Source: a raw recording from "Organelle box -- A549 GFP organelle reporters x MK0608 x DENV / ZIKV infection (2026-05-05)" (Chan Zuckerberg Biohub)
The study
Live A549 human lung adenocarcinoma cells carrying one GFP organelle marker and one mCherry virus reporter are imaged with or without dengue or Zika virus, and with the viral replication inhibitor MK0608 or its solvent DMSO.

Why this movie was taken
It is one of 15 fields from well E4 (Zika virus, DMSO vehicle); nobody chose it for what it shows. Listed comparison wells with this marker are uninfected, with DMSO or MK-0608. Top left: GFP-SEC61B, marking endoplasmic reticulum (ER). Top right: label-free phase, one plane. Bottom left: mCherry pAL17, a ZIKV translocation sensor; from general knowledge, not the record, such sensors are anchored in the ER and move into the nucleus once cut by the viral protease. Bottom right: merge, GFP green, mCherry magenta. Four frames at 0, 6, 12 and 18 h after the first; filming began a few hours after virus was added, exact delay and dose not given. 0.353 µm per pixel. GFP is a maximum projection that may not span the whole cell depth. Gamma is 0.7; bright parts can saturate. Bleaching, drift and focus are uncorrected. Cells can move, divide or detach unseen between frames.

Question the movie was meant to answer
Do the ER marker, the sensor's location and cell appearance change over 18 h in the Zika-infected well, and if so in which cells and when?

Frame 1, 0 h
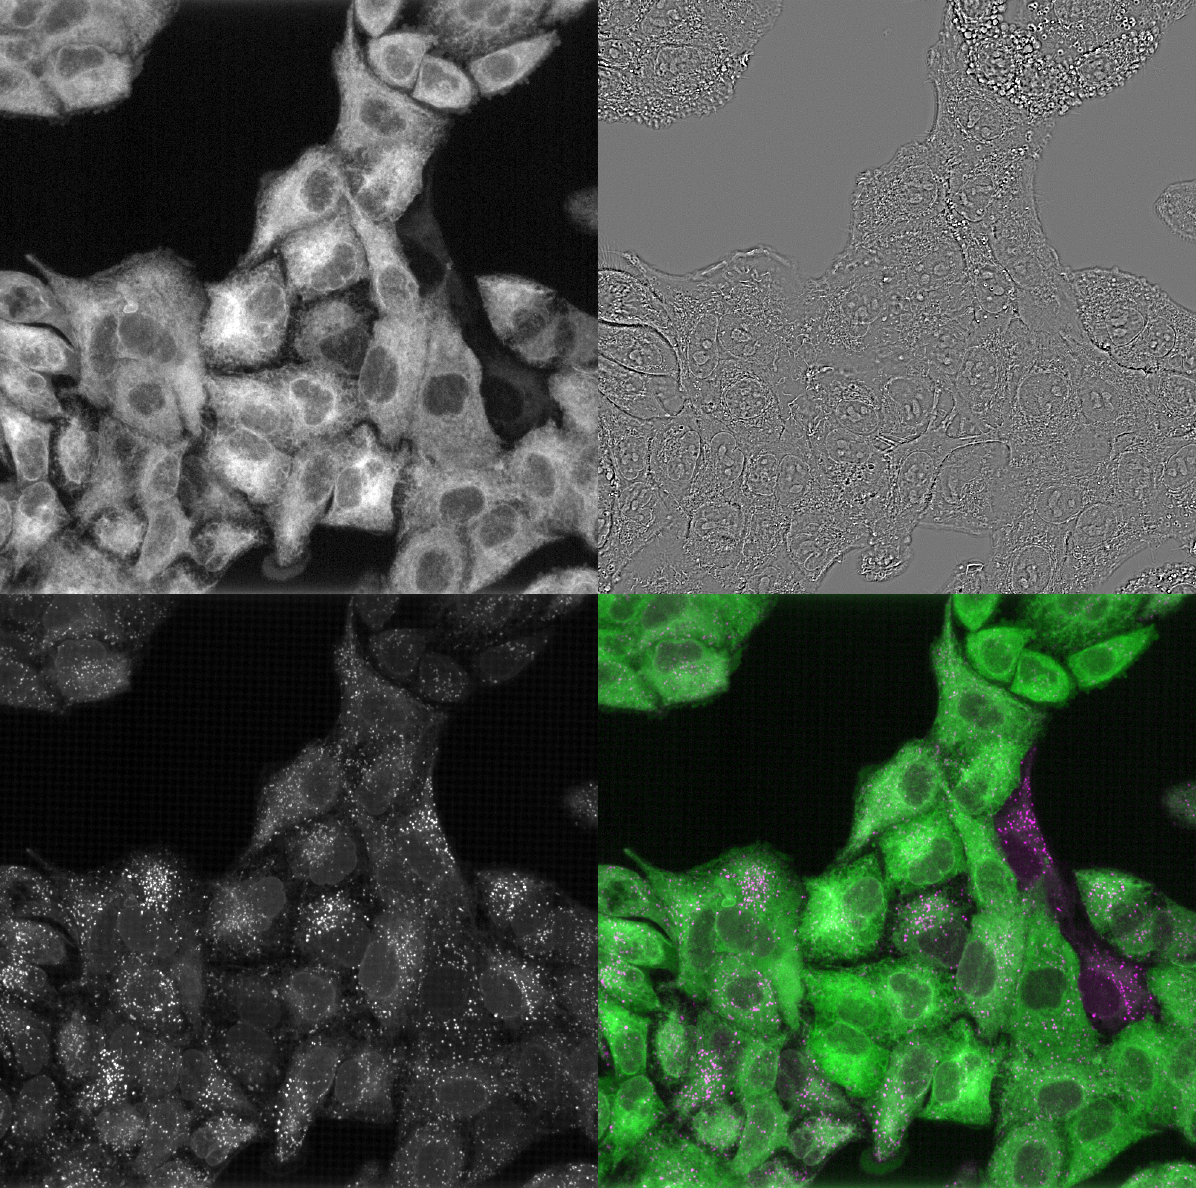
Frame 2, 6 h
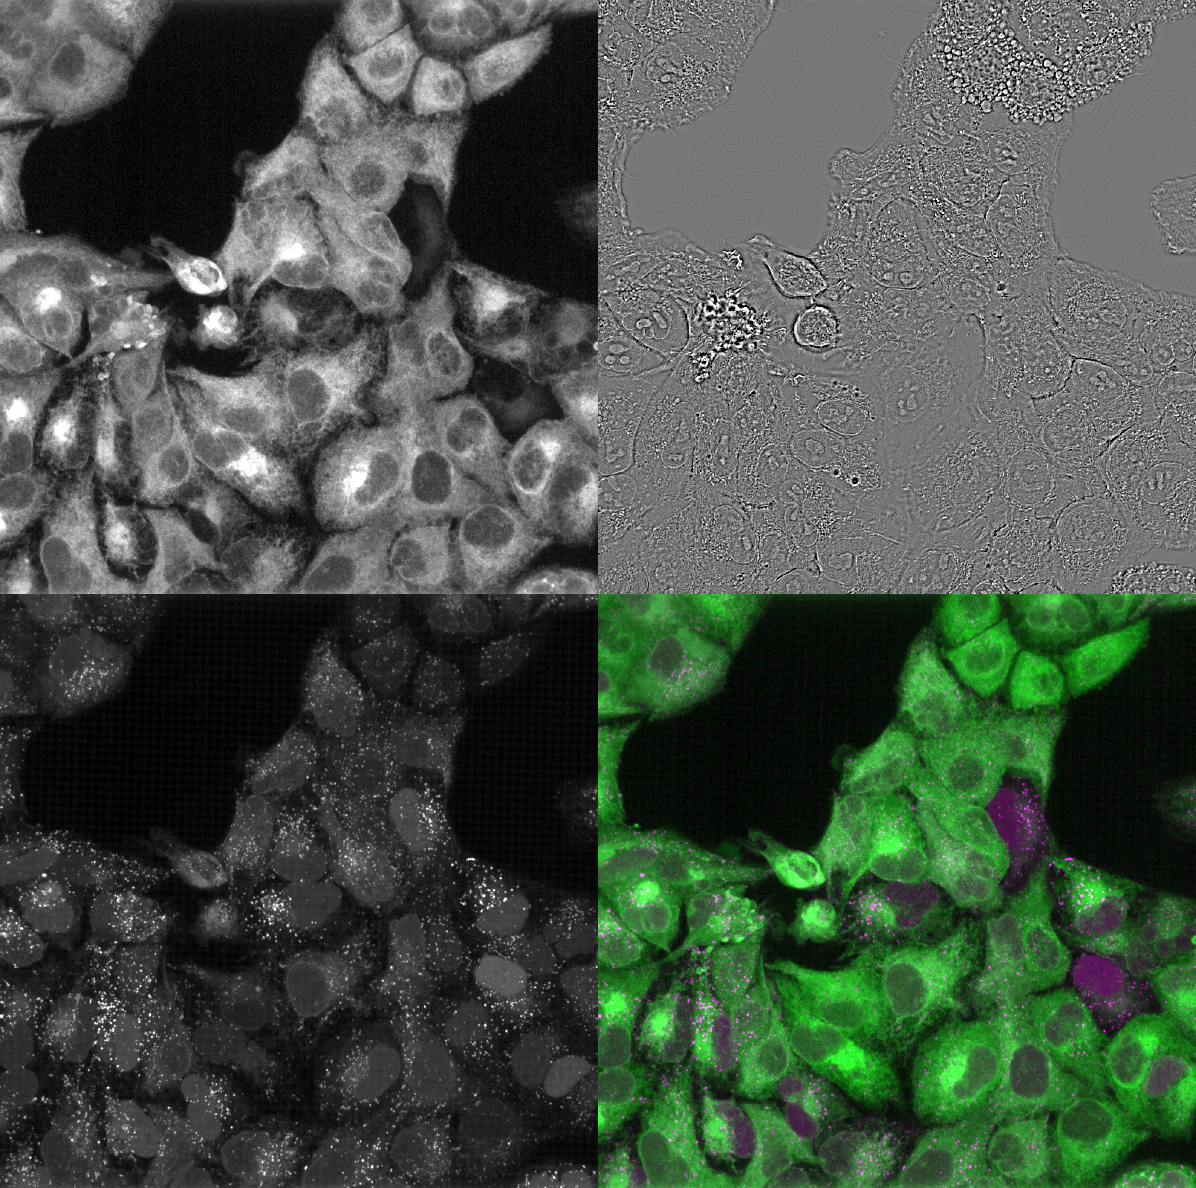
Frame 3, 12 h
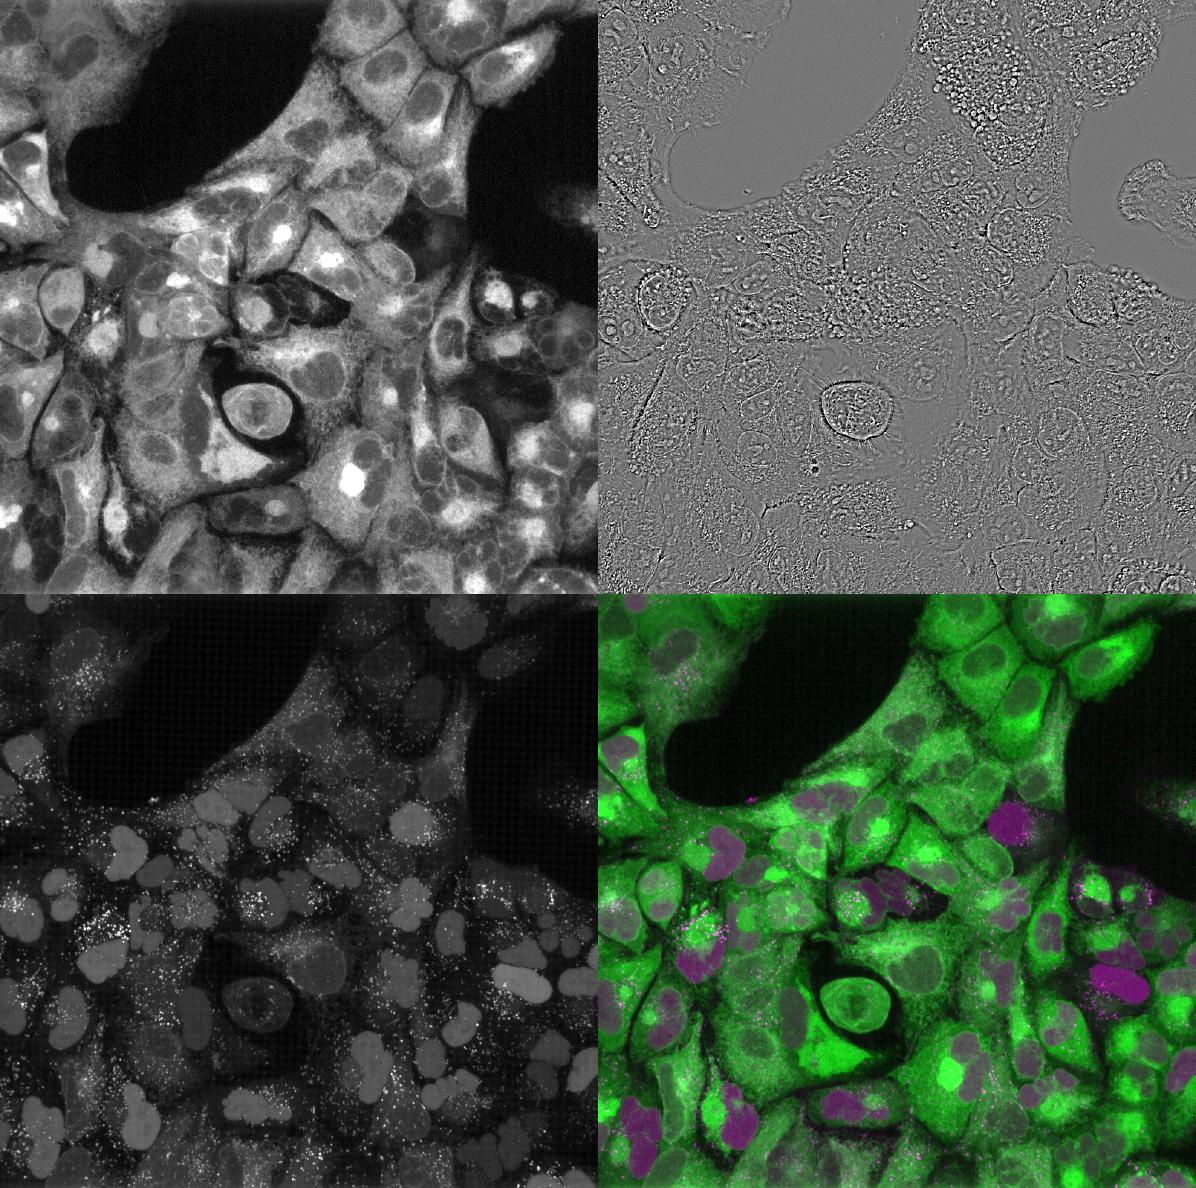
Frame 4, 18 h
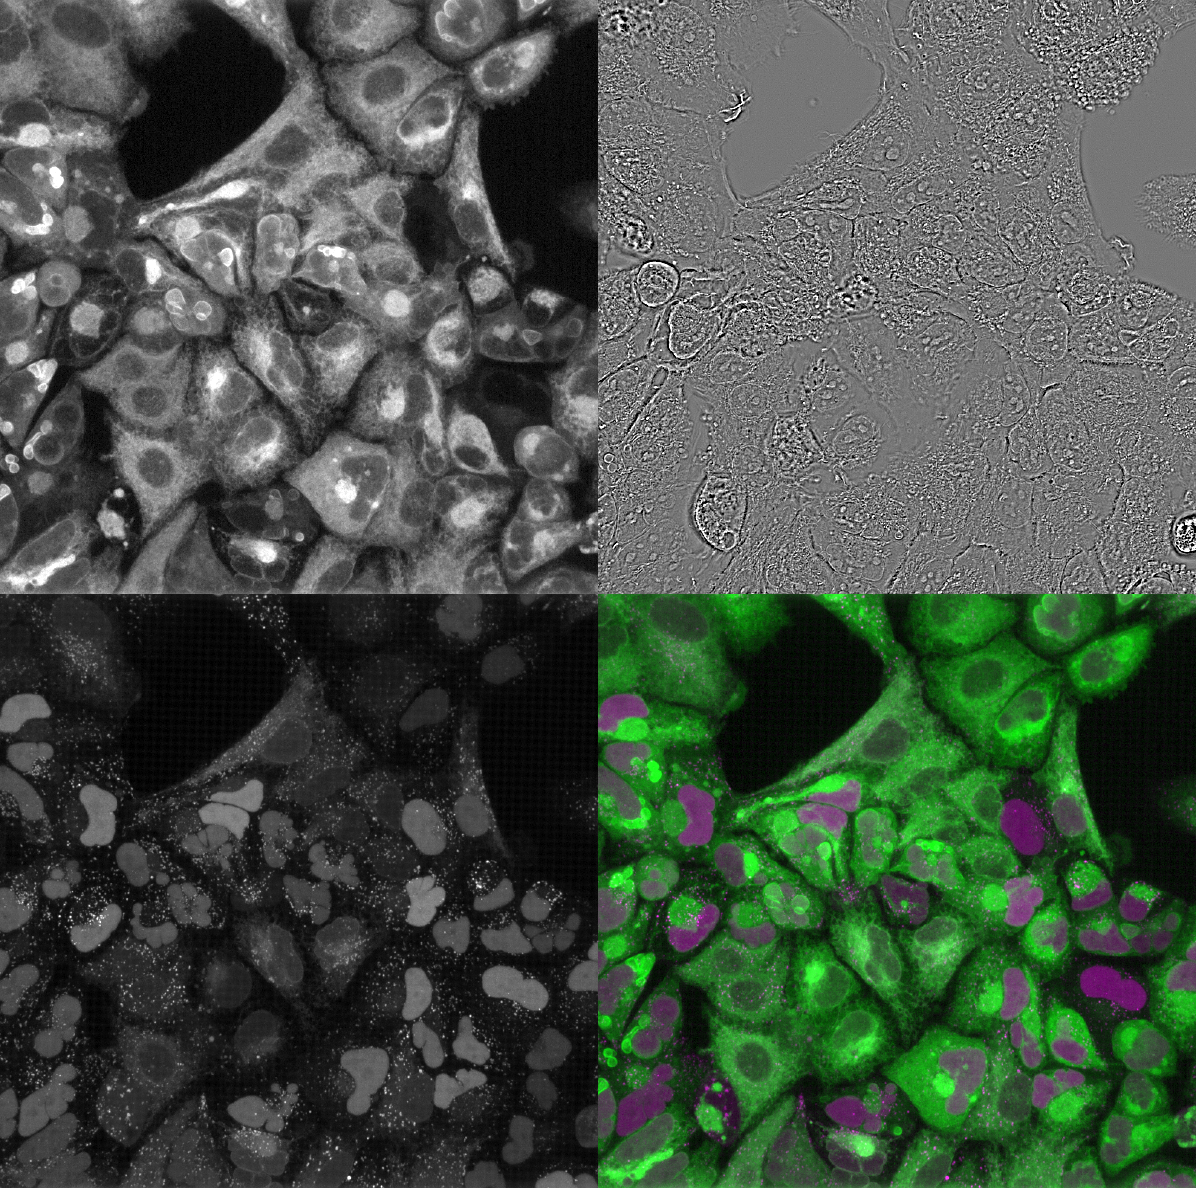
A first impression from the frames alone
Smooth, sensor-free SEC61B bodies, solid or ring-like, appear late beside the compact ER masses. Seen: at 18 h many remodelled cells carry groups of sharply bounded SEC61B-rich bodies, some solid and some with a bright rim and dim centre. These were rare at 12 h. The small ones lack sensor, so they are not nuclear fragments. The earlier notes report none in uninfected cells with the same marker. Known: flaviviruses make convoluted membranes, and Zika can induce ER-derived vacuoles. Inference: the solid and ring forms may be two states of one structure, such as stacked whorls and swollen or hollow ER, or two different structures. Late appearance next to the masses suggests they derive from them, but 6 h gaps hide how they form. Overexpressed tagged SEC61B could still cooperate with infection to form stacks.

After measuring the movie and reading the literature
Late ER balls and rings in Zika-infected cells
In three fields of one Zika-infected well, a few bright-rimmed hollow bodies of the ER marker SEC61B were picked out only in the last frame (8 of 86 detected objects at 18 h, none of 50 at 12 h), while solid ones began earlier; some rings turned out to be lobes of the nucleus.

What cannot be tested comes first. Cause, membrane structure and origin need electron microscopy, a luminal ER marker, infected cells without the tag, infected cells with MK-0608 and faster z-stacks; none exists here. All infected fields are one well. An automated search for phase outlines came out at chance over 80 bodies, although it recovered only two of nine hand-picked ones.

What is seen: compact SEC61B masses stand beside nuclei by 6 h, and by 18 h smaller, sharply bounded bodies are also present. Closed, high-contrast GFP objects numbered 0, 3, 12 and 28 at 0, 6, 12 and 18 h in the main field; two further infected fields ended at 23 and 35, and three uninfected fields at zero. Dimming and focus do not explain the rise. Crops show that these counts pool smooth bodies, compact masses and puncta, and that the detector finds only 6 of 17 hand-picked bodies or rings. They measure ER condensation, not one pure structure.

Two corrections follow. First, lateness fits the rings better than the solid bodies. By eye, rimmed bodies were 8 of 86 detections at 18 h, in two of three fields, against 0 of 50 at 12 h, 0 of 20 at 6 h and 0 of 19 uninfected; a profile criterion found 2 of 50 at 12 h. Solid balls were already present by 6-12 h in E4_15, and about three isolated ones occur in uninfected fields. Second, 'sensor-free' is true of most objects, not all: 49 of 71 measurable ones are low, 16 intermediate and 6 high. Three striking main-field rings are filled with sensor, and the ring forms near the gap at 12 h lie over sensor-filled nuclear lobes. These are best read as nuclear lobes in a bright envelope. Five of eight detected 18 h rings have low sensor and are candidate ER-bounded bodies. Maximum projection can overlay a body on a nucleus, and saturation can hide a hollow centre, so the solid/ring split is soft.

The best reading (about 60%) is infection-associated packing or swelling of ER, mixed with nuclear lobes. The nearest opened paper, PMC8026990, shows GFP-SEC61B rings of up to 5 µm after drug stress, proved by electron microscopy to be whorls. Zika vacuoles and toroidal compartments are also reported. What is left as new is only the live timing of such bodies in Zika-infected A549 cells, and Monel 2017 could not be opened to check it.

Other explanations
(1) Rings are nuclear lobes or micronuclei with a bright envelope. For: three striking main-field rings are sensor-filled, the 12 h rings are too, and lobed nuclei occur uninfected. Against: 5 of 8 detected rings at 18 h have low sensor. About 12% as the whole explanation of rings; near certain for some.
(2) Replication compartments, spherical or toroidal. For: known perinuclear ER-rich compartments, often toroidal, and about 8 of 28 main-field detections are compact masses. Against: several small smooth bodies can sit beside a separate mass. About 12% for small bodies; likely for masses.
(3) OSER stacks from tagged SEC61B. For: tagged ER proteins can zipper membranes (cited in PMC8026990), and about 3 solid balls occur uninfected. Against: no uninfected field shows accumulation or rings; SEC61B overexpression did not increase whorls in that paper. About 5% alone; cooperation with infection is open.
(4) Dying-cell fragments or debris. For: blebbing and rounded cells at 6 h, and bright spots at cell edges among detections. Against: the clear rings lie in spread cells. About 8% overall.
(5) Projection, saturation or focus artefact. A maximum projection can stack a body over a nucleus, raising its sensor reading, or fill a hollow body; saturation hides hollow centres; unseen z-shifts could alter ring visibility at 18 h. It does not explain the infected/uninfected difference, because layout and contrast are shared, and the rise survives normalisation and blur. About 3% for the bodies; it may well affect the solid/ring split.

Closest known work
Nearest opened: PMC8026990 (passages). Stress drugs turn the ER into rings up to 5 µm, about 3 per cell, labelled by GFP-SEC61B and endogenous SEC61B and shown by EM to be whorls. Same marker, shape and size; differs in being drug stress, with no Zika in the passages read. Captions of its Fig. 1 suggest the closest look-alike images (not viewable here).
PMC6971992 (passages): review of ER-derived vacuoles and paraptosis-like death in Zika infection, citing Monel 2017. Same virus and ER origin; vacuoles rather than solid SEC61B bodies. Monel 2017 (PMC5470047) could not be opened.
PMC7508361 (passages): Zika-infected myoblasts with vacuolisation, ER membrane development and nuclear alterations by EM at 48 h; other cells, fixed.
PMC10754076 (passages): live ER clusters merging into perinuclear compartments in Zika-infected HeLa cells; matches the masses, no hollow bodies in the passages read.
PMC13517270 (passages): toroidal or spherical Zika replication compartments, usually one large structure around the centrosome.
PMC9640912 (passages): live ER plus protease-released nuclear reporter in dengue; reports ER expansion.
PMC2737311, PMC8430881 (abstracts only): OSER structures from overexpressed ER proteins.
Left as new: only the live timing of small SEC61B balls and rings in Zika-infected A549 cells.

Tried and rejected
Top-hat counts marked ordinary perinuclear ER. High-threshold ridges missed visible rings (its lower threshold did separate 44-68 infected from 10-19 uninfected at 18 h). The phase-outline test was at chance over 80 bodies and its control recovered 2 of 9, so it neither supports nor refutes vacuoles. Fixed sensor cutoff replaced by local normalisation, lowering the sensor-free share. Proximity to sensor-positive nuclei was only slightly above random at 18 h (0.57 v 0.41, 0.52 v 0.42, 0.66 v 0.43, untested) and at 12 h was below random in E4_3 (0.43 v 0.47); not relied on. The field-overlap check locked onto a fixed (0,0) pattern and is uninformative. Morphology sorting was by eye and unblinded.

